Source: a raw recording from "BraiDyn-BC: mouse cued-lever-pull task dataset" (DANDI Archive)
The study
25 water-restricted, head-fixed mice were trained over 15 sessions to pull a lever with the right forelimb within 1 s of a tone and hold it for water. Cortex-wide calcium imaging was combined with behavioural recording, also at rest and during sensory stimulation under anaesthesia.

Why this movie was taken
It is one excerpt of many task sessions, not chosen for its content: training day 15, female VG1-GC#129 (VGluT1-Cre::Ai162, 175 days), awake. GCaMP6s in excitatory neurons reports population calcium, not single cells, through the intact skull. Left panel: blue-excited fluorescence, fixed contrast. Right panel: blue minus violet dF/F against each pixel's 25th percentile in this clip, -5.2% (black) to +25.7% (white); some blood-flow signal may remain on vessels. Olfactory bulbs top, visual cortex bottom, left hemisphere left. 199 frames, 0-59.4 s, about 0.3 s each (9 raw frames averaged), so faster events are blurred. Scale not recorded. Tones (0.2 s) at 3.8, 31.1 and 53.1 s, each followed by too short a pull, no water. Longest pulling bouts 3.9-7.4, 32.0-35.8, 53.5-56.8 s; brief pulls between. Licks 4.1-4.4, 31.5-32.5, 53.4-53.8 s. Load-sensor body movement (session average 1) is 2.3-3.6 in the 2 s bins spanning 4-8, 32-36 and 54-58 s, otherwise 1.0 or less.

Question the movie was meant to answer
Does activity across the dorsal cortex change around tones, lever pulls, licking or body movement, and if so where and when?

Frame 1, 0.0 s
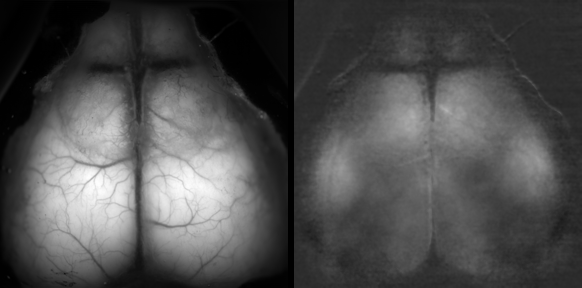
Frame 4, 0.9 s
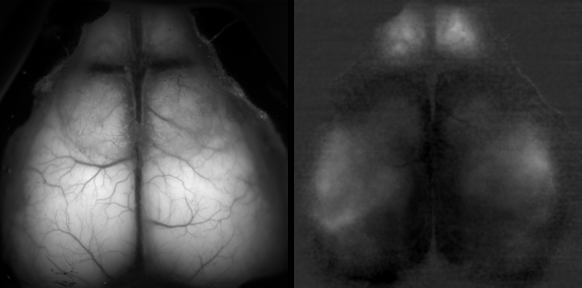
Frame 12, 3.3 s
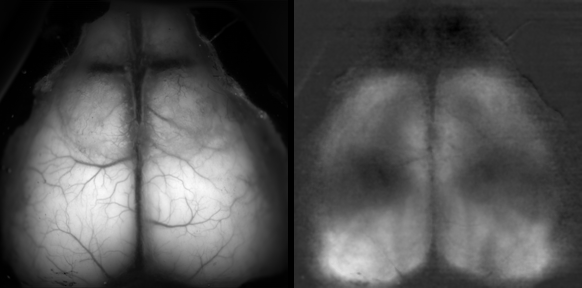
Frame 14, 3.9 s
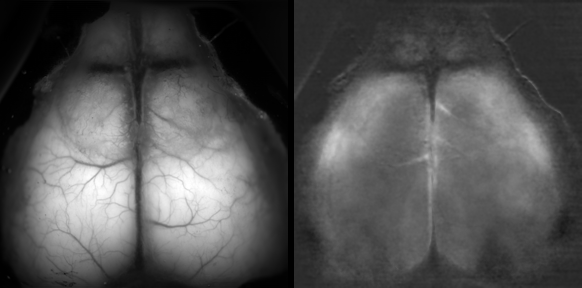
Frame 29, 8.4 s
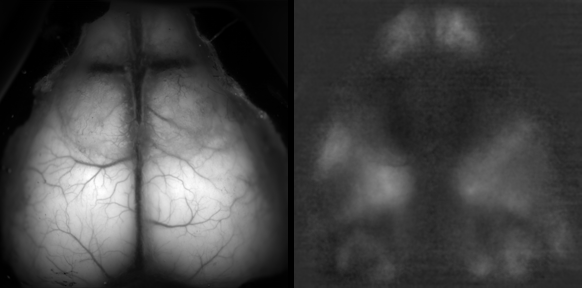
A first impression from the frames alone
Each tone arrives 3.7-4.0 s after the last lever pull, so the tone may be predictable and the pre-tone brain state selected. From the recorded times, the gap from the last pull to the tone is about 3.7 s (0.1 to 3.8 s), 4.0 s (27.1 to 31.1 s) and 3.7 s (49.4 to 53.1 s). Gaps ended by another brief pull are mostly about 2.4-3.9 s. Inference: the task may give a tone only after a pull-free wait, and early pulls may restart that wait. The animal could then time the tone from its own last pull. The frames fit a selected state: both bulbs are low before all three tones (3.3, 30.9, 52.5 s), and frontal or midline activity is already rising, strongly before the second. Tone-aligned averages would then also be aligned to time since the last pull, which changes how 'anticipatory' activity should be read. The notes do not make this link.

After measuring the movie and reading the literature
Tones come only after a pull-free wait
In 35 of 39 checkable cases the tone came 3-4 s after the mouse last pulled (or last missed a tone), because the task restarts a random wait after early pulls, a rule the authors state; whether the animals, or their brain activity before the tone, use this timing remains untested.

First, what could not be tested: whether mice use the timing, and whether any pre-tone rise grows with training. That needs whole sessions, naive or rest recordings and face video. One test also went partly against my reading: at matched time since a pull, waits that reach a tone have borderline lower bulb and higher midline activity than waits ended by a pull (p 0.05-0.12 and 0.023-0.15 over five windows, uncorrected, mostly one mouse).

The timing itself is solid. In this movie 3 of 3 tones came 3.7-4.0 s after the last pull. Counting from the last pull, or from the end of the response window after a missed tone, 35 of 39 tones in six movies follow a 3-4 s wait. The reader's guess that early pulls restart the wait is right and published: a random 3-4 s interval, extended by another 3-4 s by any pull (Fig. 3 caption). The four exceptions are all mouse 54, at 4.4-4.9 s; I cannot explain them.

The brain state is partly as described. Both bulbs are low before 3 of 3 tones (2nd-19th percentile), also in the uncorrected fluorescence. Frontal and midline cortex are raised before 2 of 3; before the third they are only at the 59th and 66th percentile, and at the 25th and 35th in the uncorrected panel. The bright 30.9 s frame overlaps the second tone, but the rise had reached 13.2% in the frame before, in cortex beside the sinus.

In this movie the low bulb is not special to tones: 13 of 24 lows lie in waits that ended in a pull, and the matched level is the same in 3 tone-ended and 7 pull-ended waits. It follows time since movement. Low bulbs before tones recur in 4 of 5 other movies, a strong midline rise in 0 of 5. In three other movies, however, bulbs were less low before uncued pulls than before tones, and in the day 7 movie they were not low before tones at all. Selection by the wait is therefore the likely main cause, not the proven or only one; sniffing or arousal is inference.

Five of 14 day-15 tones were followed by a pull within 0.1 s, a hint of pulls already under way, but rounding and fast reaction remain. In the nearest other paper, PMC9671502, four of six mice learned a 3 s lever lockout.

What is left is a caution, not a discovery: tone-aligned averages here are also aligned to 3-4 s without a pull, so claims of anticipation need controls at matched waiting time.

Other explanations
1. The mouse times the tone from its last pull, and midline/frontal rise is anticipation. For: on day 15, 5 of 14 tones were followed by a pull within 0.1 s; matched-time midline difference in one window of five at p 0.023, uncorrected. Against: 0.1 s rounding, a fast tone reaction possible, pull hazard at the due time unobservable; frontal shows no matched difference in any window (p 0.39-0.97); midline not in mouse 85 v itself (-0.14 before tones) and weak at tone 3. About 25%, untested.
2. Tone-ended and pull-ended waits differ because the coming pull is being prepared or the animal is already moving in the latter. Fits mouse 54 (bulb 0.28 in pull-ended waits). About 45% as the source of the matched-time difference.
3. A spontaneous midline event fell before tone 2 by chance. A smaller one (6.8%, 18.0 s) preceded an uncued pull. About 45%.
4. Coincidental gap: excluded by the rule and 35 of 39 tones.
5. Processing. Blue-violet subtraction does not create it: the left panel shows the same bulbs and the same rise before tones 1 and 2 (correlation 0.87-1.0). Residual blood flow is not excluded, since the left panel is uncorrected. The 0.3 s average mixes pre- and post-tone at 30.9 s. The percentile baseline sets only zero. A chosen 60 s excerpt cannot make the rule but makes brain-state counts small.

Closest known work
PMC12307678 (source; opened): same task and data; states the rule. Left over: the remark that tone-aligned averages are conditioned on a pull-free wait, which follows from it.
PMC9671502 (opened, passages), nearest other paper: mice pulled a lever for water with a 3 s lockout after each pull; four of six learned it (interval peak at 3 s), body movement fell before pulls, wide-field activity changed seconds before, and analysis was restricted by preceding pull-free time. Differs: no tone, self-initiated pulls, no bulb result in the passages read.
PMC13313688 (opened, passages): required no-lick window before stimuli and analysed wide-field activity and posture in it; different task.
PMC5938715, PMC11911442 (abstracts only): human temporal expectation. PMC12779545, PMC11016285 (abstracts only): movement signals in tasks.

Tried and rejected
Cannot be run here: learning across days (day 5 clip has five answered tones, day 7 almost no pulls), naive or rest recordings (none offered), task code, whole sessions. Run: shifted-time test in six movies; pooled matched waits, no region differs; stratified matched waits, bulb and midline borderline, which goes against my first conclusion that nothing differs; negative control before uncued pulls, which agrees in the main movie but not in the other three with pulls; left-panel control. Fast pulls: from hazards 0.80, 0.37, 0.14 per s I estimate about 0.8 by chance v 5 seen, not claimed because hazard at the due time is unobservable; day 5 had 0 of 5. Day 7 movie: bulb not low before tones (69th percentile of shifts). No repeated frames in any movie; first script failed.

